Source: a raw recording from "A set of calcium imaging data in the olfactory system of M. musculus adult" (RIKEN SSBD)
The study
In vivo two-photon GCaMP imaging of the adult mouse olfactory system, covering sensory neuron cell bodies, their axon terminals in olfactory bulb glomeruli, and mitral/tufted (M/T) cell dendrites and cell bodies. Activity is compared during nasal airflow and during odors at several dilutions.

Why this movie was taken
It is one of repeated trials of the same field (posterior2) at airflow rates 50, 100 and 200; this is rate 100 (probably mL/min), trial 2. It shows M/T cell dendrites in glomeruli; GCaMP (variant not recorded) brightens when calcium rises. Both panels show the same 509 x 509 µm field, 1.99 µm per pixel. Left: fluorescence in gray, fixed contrast, lightly smoothed. Right: dF/F against the mean of 0-9 s, 4 µm blur: black no change, red +30%, yellow +80%, white +150% or more, blue -25%, cyan -50%. 104 frames, 0.429 s apart, 0.0 to 44.2 s of a 45 s recording. Airflow times are not recorded; onset near 13 s is only inferred from other sampled trials, and the end is unknown. Frames are 3-frame running means, without motion or bleaching correction; detector offset is not subtracted. Single sniffs cannot be resolved, and fast flicker or banding may be aliasing.

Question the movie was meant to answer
Does M/T dendrite calcium signal change during nasal airflow in this trial, and if so where, when and in which direction?

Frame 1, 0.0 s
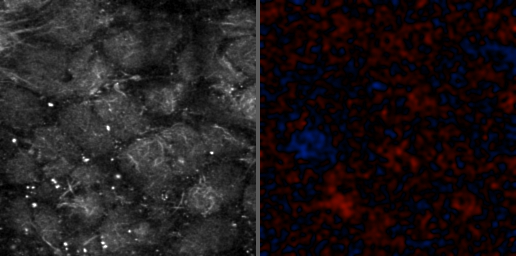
Mitral and tufted (M/T) cells, the output neurons of the olfactory bulb, each send an apical dendrite into a glomerulus, where it branches into a tuft. Here the GCaMP-filled tufts form rounded, hazy domains, some threaded by bright dendritic branches. The darker seams between them probably hold unlabelled juxtaglomerular cells and vessels; the scattered bright puncta may be autofluorescent or indicator-filled debris.

Sensory axons carrying one receptor type converge on each glomerulus and excite the tufts with glutamate, while periglomerular and short-axon cells inhibit both the axon terminals and the tufts. Tuft calcium therefore reports the balance of drive and inhibition. In other work, many olfactory sensory neurons also respond to mechanical pressure, so airflow alone could excite some glomeruli and, through local inhibition, quiet others. This trial tests that at the intermediate flow rate.

The network is now at rest but not silent: most of the field stays near its own 0–9 s mean, with only fine-grained noise. One glomerulus-sized patch sits below its mean, while the tuft with thick bright branches below it sits modestly above. These opposite departures probably reflect spontaneous or breathing-linked activity differing between glomeruli, though a single frame cannot exclude slow drift.

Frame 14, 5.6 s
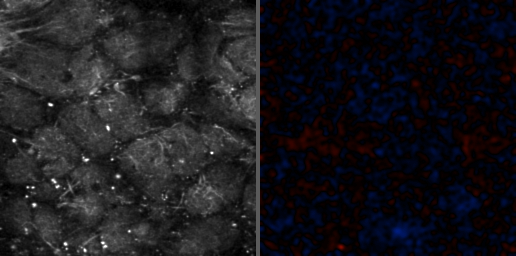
The M/T network is still at rest, with individual glomeruli fluctuating on their own and no field-wide response. The glomerulus that began below its mean partly recovers, dips again at about 2.6 s, then returns to slightly above its mean by 5.6 s. This reversal argues against the slow drift I left open. A small tuft near the posterior2 field's lower edge rises at 2.6 s and falls below its mean by 5.6 s, while the thick-branched tuft loses its early elevation within a second.

These changes fill whole glomeruli but differ between them, so each glomerulus probably behaves as a unit. In other work, sister M/T cells share sensory input and are coupled by gap junctions and glutamate spillover, which would synchronise their tufts. Breathing-linked input or local bursting could drive the swings, though aliasing obscures their true rhythm. They set the size a later airflow response must exceed.

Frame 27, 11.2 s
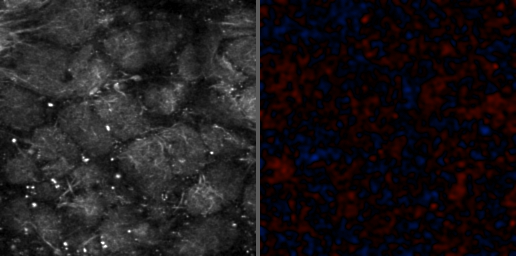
The M/T network is still driving itself, and one glomerulus goes through a full slow swing. The tuft I have been following on the posterior2 field's left side rises as a unit at 6.4-7.3 s, passes its mean by 8.6 s, falls below it at 9.4-10.3 s and has mostly recovered by 11.2 s. With its earlier low near 3 s, low phases come about 7 s apart. That is much slower than breathing, so network bursting or slow modulation may drive it, although aliased breathing could look the same.

The small tuft near the lower edge is low at 5.6-6.4 s and high at 8.6-10.3 s, again opposite to that glomerulus. Short-axon cell inhibition could couple them, but the two show no such opposition at rest in other trials of this field, so chance is likelier. Other glomeruli rise briefly at different times, including one at the left edge at 11.2 s.

Averaged over a glomerulus, changes in both directions stay within about 10% of the mean, and no synchronised, lasting response has begun.

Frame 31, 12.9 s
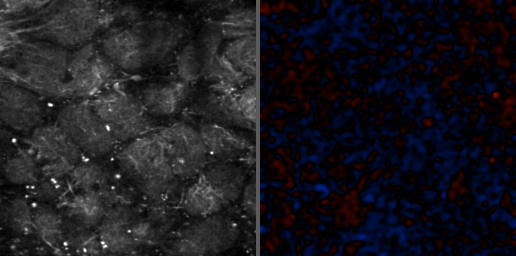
The M/T network shows no airflow response yet. Its weak local swings continue over a very slight, patchy fall in signal. From 12.0 s, tufts along the lower edge slip about 3-5% below their means and central ones by 1-2%, less than the resting swings. The fall runs across glomerular borders, unlike the single-glomerulus swings seen earlier. Reduced shared drive could do this, and so could noise, slight tissue movement or a blood-volume change. Other trials of this field show no consistent fall at this moment, so it is probably not a step toward the airflow response.

A few glomeruli depart from this trend. The thick-branched tuft in the lower left, whose straight dendrites cross, sits 2-4% above its mean, while the left-edge glomerulus that was high at 11.2 s fades by 12.0 s. Separate sensory drive may persist, but none of these rises exceeds the resting swings.

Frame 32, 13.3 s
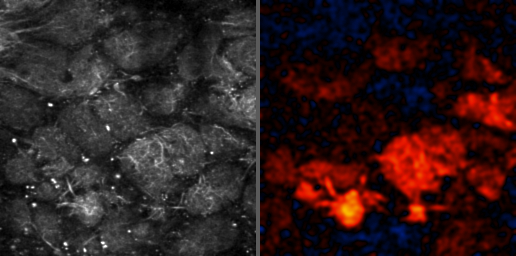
Several M/T tufts are now excited together, the first event to clearly exceed the resting swings. Within one frame, the lower-left tuft with straight, crossing dendrites climbs about 45% above its mean, a small tuft below the large central glomerulus about 35%, and the central and right-edge glomeruli about 20-25%. The structures brighten in place, without paired gains and losses along their edges, which argues against movement.

Five other trials of this field, at three flow rates, begin in this same frame, so a spontaneous burst is unlikely. Airflow-activated sensory axons are probably releasing glutamate onto these tufts. Straight dendritic shafts outside the tufts brighten too; in other work, dendritic spikes raise calcium in this way.

The apparent selectivity is partly scan timing. The field is probably read line by line, and the response grows smoothly toward one side of the field, even within the central glomerulus. Yet the right-edge glomerulus leads the middle pair at a similar scan position, so some real difference in onset or strength remains.

The top of the field and a small upper-central glomerulus dip slightly, too little to establish inhibition.

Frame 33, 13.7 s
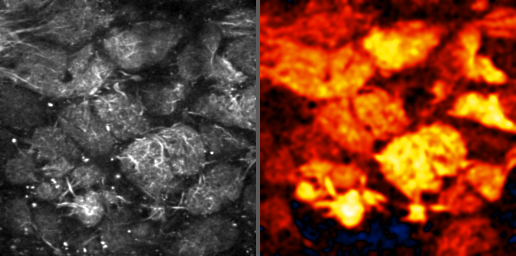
Excitation has now recruited most of the M/T population, so the selectivity at 13.3 s was partly a matter of timing. The early responders keep climbing within one frame: the large central and right-edge glomeruli reach about 70-80% above their means, and the crossing-dendrite tuft roughly doubles. The large upper-central glomerulus, barely raised before, nearly catches them at about 70%, while the broad upper-left glomeruli and the adjoining middle pair rise about 40-55%. Much of this unequal growth probably reflects scan order and the running mean rather than slower recruitment, because the lag follows position along the scan and recurs in other trials.

Glomeruli fill to their borders while the seams stay dark, and dendritic branches sharpen in place, supporting calcium entry across whole tufts, probably driven by glutamate.

The response is still uneven. A dim left-side glomerulus barely changes, and in the small upper-central one the branches on one side rise about 25% while the rest lags. The dip at the top of the field has reversed, so it was not lasting inhibition. A lower-edge tuft remains about 5% below its mean, but tufts there were already dipping before onset, so airflow-driven inhibition remains unproven.

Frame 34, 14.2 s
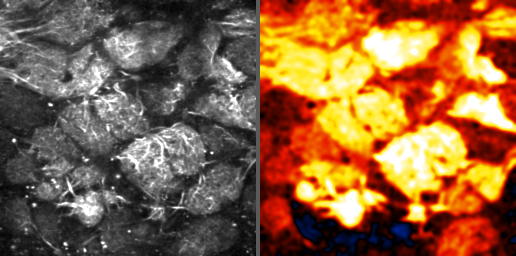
M/T tufts reach nearly full excitation together, and the apparent laggards close the gap. The large central, upper-central and right-edge glomeruli reach about 115-135% above their means, while the upper-left glomeruli and the middle pair climb from about 40-55% to 90-110%. Sensory glutamate release probably continues, with recurrent excitation among sister M/T cells adding to it. However, the running mean turns an abrupt jump into just such a three-frame climb. Allowing for it, most tufts go from near rest to near full size within about two frames, so slow recruitment of late glomeruli is not needed.

The small upper-central glomerulus, whose branches on one side began to rise at 13.7 s, now rises throughout, to about 55% in those branches and 30% elsewhere. It is weakly driven rather than unresponsive. The dim left-side glomerulus changes by only about 13%, so the strength of recruitment differs between glomeruli.

The small lower-edge tuft stays about 7% below its mean beside strongly excited tufts. Reduced sensory drive or lateral inhibition could hold it there, but its dip began before onset and has deepened little.

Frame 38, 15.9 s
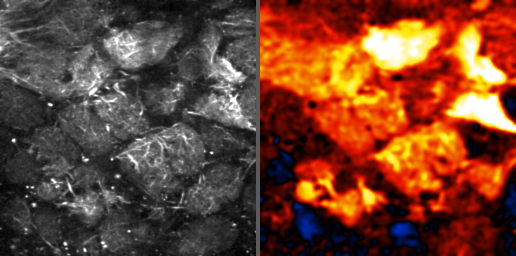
The M/T population peaks near 14.6 s and then splits: most tufts lose calcium quickly, while a few hold their response. By 15.9 s the crossing-dendrite tuft and the large central glomerulus fall to about 50% above their means, and the middle pair and upper-left glomeruli to about 35-70%. The large upper-central and right-edge glomeruli, with the elongated tuft above the latter, stay near 120-140% on average, with cores at the top of the scale. Peak height therefore did not predict a lasting response.

Slow GCaMP decay alone is unlikely to explain this split, so the sustained tufts probably still receive input. The others may be losing it through sensory adaptation, presynaptic inhibition or periglomerular inhibition. Whether airflow continues is unknown.

Two lower-edge domains fall as compact glomeruli, to about 9-12% below their means: the small tuft that swung before onset and a small oval glomerulus beside the crossing-dendrite tuft, which had been quiet. The oval one's fall is several times its resting variation, and both fall in other trials of this field, so drift or a chance swing is a poor explanation. Local inhibition could do this, but so could reduced glutamate input, which usually accompanied M/T suppression in other work (PMC8059884).

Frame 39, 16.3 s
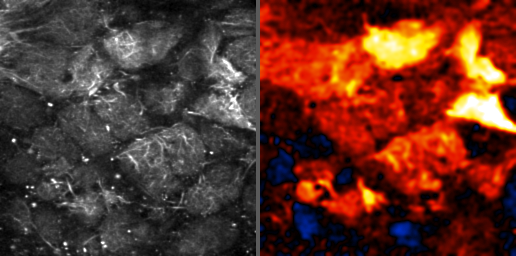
The M/T population keeps losing calcium, and the decline now reaches tufts that seemed to be holding. Within one frame the large upper-central glomerulus and the elongated right-side tuft fall from above 120% to roughly 100% above their means. Only the right-edge glomerulus keeps a saturated core. The split I described at 15.9 s is therefore partly a difference in delay, which saturation hid. The central glomerulus drops to about 30% and the middle pair to just over 20%, while a compact branched process beside the crossing-dendrite tuft fades less than that tuft. It may belong to a cell with its own drive.

The left-edge glomerulus dips a little further, to about 4% below its mean, and nearby left-side domains reach their resting level, while the two lower-edge domains hold at about 9-12% below. Inhibition outlasting fading excitation could produce this, probably through periglomerular or short-axon cells, but withdrawn tonic drive would look similar.

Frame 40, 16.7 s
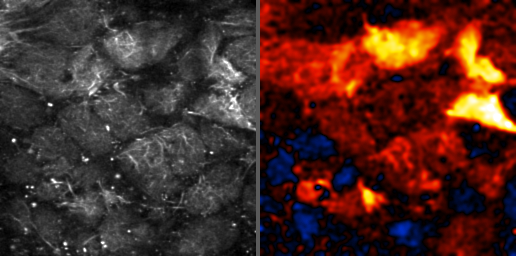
M/T excitation keeps draining from the middle of the field, while a few outputs stay driven. The middle pair falls to about 10% above its mean, the limit of its resting swings, and the large central glomerulus to about 15%. The right-edge glomerulus falls to about 115% with part of its core still saturated. The upper-central and elongated right-side tufts lose another 20-25 points, down to about 70-80%. They lag the central tufts rather than being exempt, but at 16.7 s they still hold several times more signal.

Within the central glomerulus, curved dendritic branches stay at about 25% while the surrounding fine tuft falls to about 10%. Both lose calcium by nearly the same proportion per frame, so the branches stand out because they started higher, not because they clear calcium more slowly. The compact process beside the crossing-dendrite tuft fades more slowly than that tuft, so it may receive its own drive.

The left-side dips widen, with several domains 4-9% below their means, and part of the lower-right glomerulus newly falls slightly below its mean. Their patchiness argues against uniform bleaching and fits inhibition outlasting excitation, although lost tonic drive remains possible.

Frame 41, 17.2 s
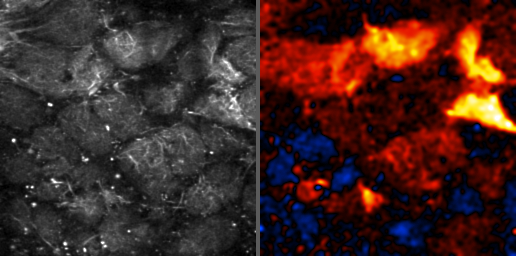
Part of the M/T population has left its fast decline and entered a slower tail. The central glomerulus, middle pair and crossing-dendrite tuft lose 8% of their mean or less in this frame, not the tens of percent lost near 16 s. The sustained tufts are still falling faster: the upper-central and elongated tufts to about 60-70% above their means, and the right-edge glomerulus to about 100%, still the strongest. Where the steep fall is over, remaining calcium probably reflects slow clearance plus weak continuing input.

The upper-left glomeruli stay about 20-30% above their means while the middle pair sits below 10%, although both groups climbed to similar heights at 14.2 s. Peak size therefore does not set duration; local differences in sensory drive or inhibition probably do.

The central glomerulus's curved branches and surrounding tuft keep fading in proportion. The compact process drops from about 50% to 40%, so its persistence needs less separate drive than I suggested.

Left-side domains lie about 5-10% below their means and deepen only slightly. Their stability fits lasting inhibition or lost tonic drive equally well.

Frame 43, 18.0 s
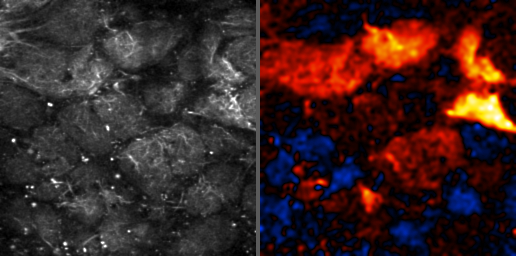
The M/T network is now diverging: excited tufts settle or fade slowly while more neighbours fall slightly below rest. The right-edge glomerulus stops falling and holds near 95% above its mean for three frames, so its cells must still receive input. The central glomerulus settles at about 10-15% and the upper-left glomeruli at about 20-27%, suggesting weak continuing input there too. The upper-central and elongated tufts still fade, to about 45-50%.

A domain wedged between the right-edge and central glomeruli goes from near its mean at 17.2 s to about 4% below. That is small but beyond its own resting variation, and other trials of this field show a similar dip. The lower-right domain deepens from about 6% to 12% below, and the glomerulus at the lower-right edge drops from slightly above its mean to about baseline.

The new dip borders the most persistently driven glomerulus, and the central glomerulus's border stays in place, making movement or uniform bleaching poor explanations. Short-axon or periglomerular inhibition is a candidate, but loss of tonic sensory drive still fits.

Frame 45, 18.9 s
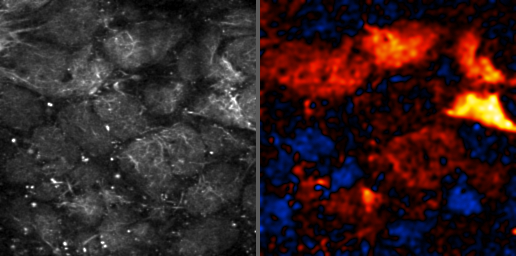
M/T excitation keeps draining slowly, so the settling at 18.0 s was only a pause in some tufts. The central glomerulus slips to about 10% above its mean, with its curved branches and surrounding tuft fading in proportion. The upper-left glomeruli fall to about 17-21%, the upper-central and elongated tufts to about 40%, and the middle pair reaches its resting level. The right-edge glomerulus declines only slightly, to about 90%, and likely still receives strong input. Whether the fading tufts still receive any cannot be judged from a decline alone.

The slight dip between the right-edge and central glomeruli holds at 18.5 s and partly recovers by 18.9 s while its strongly driven neighbour stays active, so steady inhibition from that neighbour looks less likely.

The low domains now separate. The small oval glomerulus, lowest near 15-16 s, has climbed back to its mean or just above it, while the left-side, lower-right and lower-edge domains stay about 7-12% below. Inhibition or loss of drive is therefore short-lived in one glomerulus and lasting in others.

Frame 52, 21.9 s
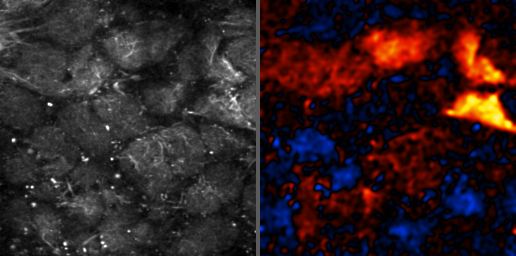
The M/T population is now sorting into glomeruli that keep receiving input and glomeruli returning to rest. The sustained tufts sag together near 19.7 s and then regain calcium, cresting near 21.0-21.5 s: the elongated right-side tuft climbs from about 32% to 45% above its mean, the upper-central from 31% to 38%, and the upper-left glomeruli by a few percent. The right-edge glomerulus, level near 80% meanwhile, slips to the low seventies by 21.9 s. Residual GCaMP decay cannot produce a regain, so these tufts are still driven. That several sag and rise together suggests a shared, fluctuating sensory drive, perhaps breathing-linked, though aliasing hides its true rhythm.

The central glomerulus fades to about 6%, with branches and tuft falling together, and the compact process weakens further. The middle pair drifts to its mean, within resting swings.

The left-side, lower-edge and lower-right domains stay about 10-12% below their means, and the small oval glomerulus creeps to about 10% above its own. The low domains have stayed down for several seconds, which fits tonic inhibition or lost drive better than brief resting swings.

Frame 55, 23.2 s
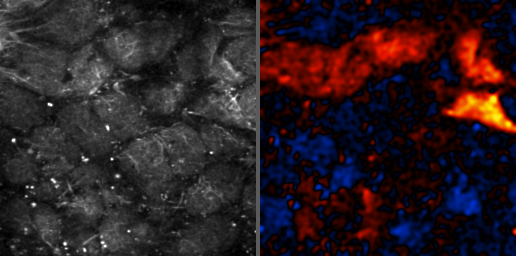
The M/T glomeruli that still carry a response lose calcium again, mostly together. The elongated right-side tuft falls from about 42% to 30% above its mean, the upper-central tuft from 33% to 22%, and the right-edge glomerulus from 73% to about 55%, though it remains strongest. Only the upper-left glomeruli differ, pausing near 22.3 s and then regaining 3-4%. The regain near 21 s was therefore one crest of a fluctuating drive, and the common decline suggests that most of this drive is shared, with small local differences.

The central glomerulus reaches its resting level, leaving only faint traces along its branches, so its response is essentially over. The middle pair stays slightly below its mean, within resting swings.

The left-side dip becomes shallower and patchier, from about 10% to 6% below its mean, while the lower-right and lower-edge domains stay 11-12% below. If inhibition holds these domains down, it is beginning to ease unevenly, although returning tonic drive would look the same.

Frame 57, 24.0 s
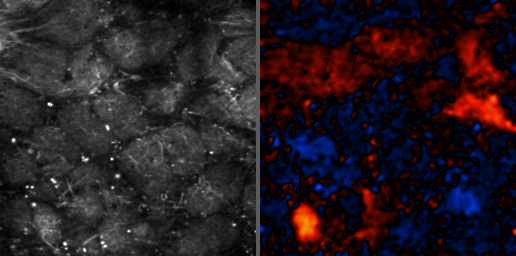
M/T tufts that held their response now lose calcium together, while a glomerulus quiet until now switches on. The right-edge glomerulus falls from about 55% at 23.2 s to 27% above its mean, the upper-central and elongated right-side tufts drop to about 10-16%, and the upper-left glomeruli also fade. This shared decline suggests loss of common drive, possibly because airflow ended, although that time is unrecorded.

The small oval glomerulus beside the crossing-dendrite tuft climbs from about 10% at 23.2 s to about 45%, more than four times the largest resting swings. This is the tuft that was suppressed near 15-16 s. The whole tuft brightens in place, so its cells probably receive a strong burst of input. Allowing for the running mean, its rise and the main collapse fall in the same frame, and five other trials of this field show it switching on within a frame of this time. That makes a spontaneous burst unlikely and leaves an airflow-off response or release from suppression.

The low patch at the left edge beside it returns toward its mean and the small lower-edge tuft begins to lift, but the left-side dip deepens again.

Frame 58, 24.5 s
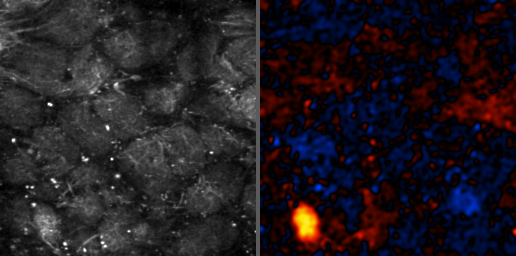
M/T tufts that had sustained their response have now lost it together and are back near the resting range. The right-edge glomerulus drops to about 11% above its mean, and the upper-central, elongated right-side and upper-left tufts to 5% or less. Such different glomeruli drop in step, within about two frames once the running mean is allowed for, which strengthens the case for a sudden loss of shared sensory drive. It comes about 11 s after the response began and at the same time, to within a frame, in other trials with a sustained response, so airflow has probably stopped, but that remains inferred.

The small oval glomerulus moves the opposite way, climbing as a whole tuft to about 70% above its mean. Its cells probably receive fresh, local excitation: an airflow-off response or release from suppression would fit.

Other sites respond more slowly. A compact right-edge domain starts to rise, and the left-edge glomerulus and small lower-edge tuft climb back toward their means. The left-side and lower-right domains stay about 7% and 12% low. Inhibition may therefore decay at different speeds, or tonic drive may return at different times.

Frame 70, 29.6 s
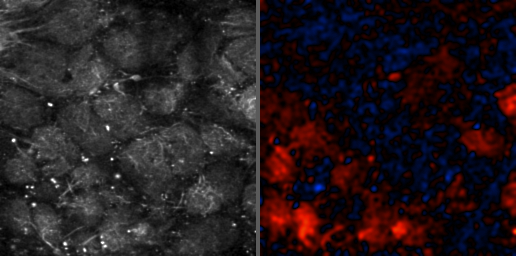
Excitation has passed to a different set of M/T tufts. The small oval glomerulus peaks near 25 s at about 80% above its mean, then fades over about four seconds to 27%. The on-responders had fallen much faster, so its input is probably tapering rather than cut off.

From 25.3 s, a left-edge glomerulus, a compact right-edge domain and the glomerulus wedged beside the central one rise, followed by a small lower-edge tuft by 27.9 s. They hold about 15-20%, 20-30%, 7-9% and 20-28% above their means, for longer than the resting swings. The central and middle tufts, strongly excited earlier, stay near or slightly below their means.

Most of the late risers had been low during the response: the oval, left-edge, wedged and lower-edge glomeruli all dipped first. The left-side domain also recovers and by 29.6 s modestly overshoots, and the lower-right one returns to or just above its mean. Bleaching cannot produce such a reversal; rebound after airflow-driven suppression fits well, and other trials of this field repeat the pattern. In other work, short-axon cell GABA and dopamine together produce rebound excitation in external tufted cells (PMC7304284), which might contribute. The compact right-edge domain is an exception: it rose at onset and never clearly dipped.

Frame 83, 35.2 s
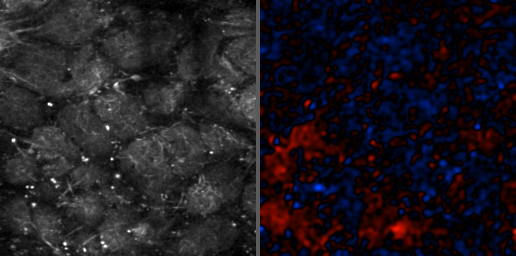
The late wave of M/T excitation is subsiding, and what remains looks increasingly like the weak, independent swings of the resting network. The small oval glomerulus falls from 27% to about 11% above its mean by 32.6 s and stays low, completing its tapering response. The compact right-edge domain and the glomerulus beside the central one also fade, mostly by 31.7 s.

Other tufts fluctuate instead. The small lower-edge tuft weakens to about 8% by 31.7 s, then regains nearly 20% by 34.3 s, while the left-side domain sags and peaks again near 33.5 s at about 13%. Local input, probably spontaneous or breathing-linked sensory drive, still reaches them. Their elevated baseline could be lingering rebound, but slow drift is possible.

One left-side patch keeps an unchanging compact low core, and nearby puncta show paired gains and losses. The tissue has stayed displaced by about 1 µm since the response, so this core is explained by displacement rather than inhibition.

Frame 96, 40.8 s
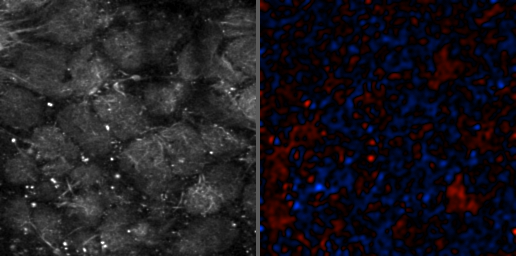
The M/T network is back to weak, glomerulus-by-glomerulus swings, with no second population response. The left-side domain sags by 36.9 s, rises again to about 8% at 39.1 s and fades by 40.8 s. Its peaks near 33.5 and 39.1 s are 5-6 s apart, close to its slow swing before airflow, but one interval cannot establish a rhythm and aliased breathing remains possible. The left-edge glomerulus stays raised while that domain sags, but both are raised at 39.1 s, along with the tuft beside the crossing dendrites, suggesting partly shared input.

The small lower-edge tuft holds about 17% above its mean until 37.8 s, then returns near it by 40.8 s. A glomerulus in the upper right rises about 10% near 38 s and mostly fades. The brightly branched lower-right tuft sits about 8-10% up from 36.0 s. This is the lower-right domain that lay about 12% low during the response, so its rise could be a slow rebound; its neighbours do not follow, so its drive is probably local.

As the lower-left elevations now subside, slow upward drift explains them less well than a fading rebound or spontaneous activity. The compact low core is unchanged, as displacement predicts.

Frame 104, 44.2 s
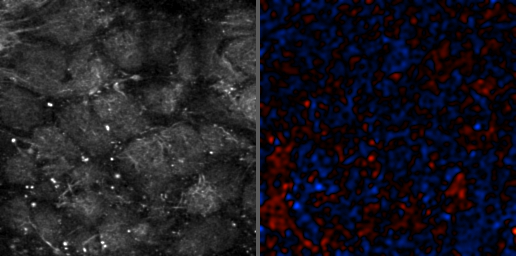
The M/T network ends the recording in weak, local swings, with no second population response. The left-side domain rises again as a whole to about 8%, strongest near 41.6-42.1 s, then falls to or slightly below its mean by 43.8 s. This high comes only about 3 s after the one at 39.1 s, so no regular 5-6 s rhythm is present; irregular bursts or aliased breathing fit better. The left-edge glomerulus sags with it until 42.9 s, but then partly recovers without it, so any shared input is incomplete. The brightly branched tuft weakens to about 1-5%, and its remaining rise is confined to one side, where slight displacement may contribute.

Across the trial, then, most tufts gained calcium from 13.3 s, and the longest responses collapsed near 24 s. A minority of glomeruli fell below rest during the response, and most of these rose above it afterward. Airflow is the likeliest cause, because other trials of this field repeat both switches at nearly the same times. The flow times remain unrecorded, and whether the decreases come from inhibition or from lost sensory drive is open.

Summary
Sensory axons excite mitral and tufted (M/T) cell tufts in glomeruli, and local interneurons restrain them, so tuft calcium reports the balance. Until about 13 s the network rested, with single glomeruli swinging up or down by about 10%. At 13.3 s several tufts brightened together, and by 13.7 s most of the population had joined, a spread that partly reflects scan order. Calcium peaked near 14.6 s, with the strongest tufts at or beyond +150%.

Responses then separated. The central glomerulus and the middle pair lost most of their calcium by 17 s, while the upper-central, elongated right-side and right-edge tufts stayed raised, fluctuating largely together, until a shared collapse at about 23.6-24.5 s. Meanwhile some left-side, lower-edge and lower-right domains sat about 5-13% below their means. As the sustained responses collapsed, a small oval glomerulus, itself suppressed near 15-16 s, rose to about 80%, peaked near 25 s and faded by about 33 s. Most other domains that had dipped then rose weakly, and irregular local swings continued to 44.2 s.

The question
Yes, with timing inferred. Most glomeruli rise at 13.3-14.6 s (13.7 s shows the breadth), far above the resting swings. The rise is transient in central and lower-left tufts and lasts about 10 s in upper-central, right-side and right-edge ones (17.2 and 24.0 s). Decreases are fewer and small (17.2 s), but they recur in the same glomeruli in other trials and most reverse after the collapse, so they are real responses rather than drift. Their cause is not shown. The oval glomerulus rises late (24.0 s). By 44.2 s the field is near baseline. Five other trials of this field, at rates 50, 100 and 200, start in the same frame. The sustained phase is nearly absent in the rate-50 trial and larger in the rate-200 trial, which links it to airflow. Flow times are unrecorded and sniff coupling cannot be resolved.

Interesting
1. Response duration differs between glomeruli and is not predicted by peak size. Sensory adaptation or presynaptic inhibition may differ between them. The difference is clear here; its cause is unknown. Imaging axon terminals and tufts together, with and without GABA-B block, would test this.

2. The oval glomerulus is suppressed first, then brightens in the same frame as the sustained collapse. It does so within a frame of 24 s in all six trials, including the rate-50 one, where the other tufts' sustained response is nearly absent. That argues against a spontaneous burst, and against release from those tufts' activity as a full explanation. An airflow-off response is likely; off-responding glomerular regions are known for odors (PMC3578271). Varying airflow duration would test it.

3. Glomeruli that dip during the response mostly overshoot afterward. Short-axon cell inhibition with rebound could explain this, but in other work M/T suppression usually accompanied reduced glutamate input (PMC8059884), so airflow may instead interrupt tonic sensory drive. Confidence in the pattern is high, in its cause low. Imaging glutamate and calcium together, with short-axon cell silencing, could separate these.

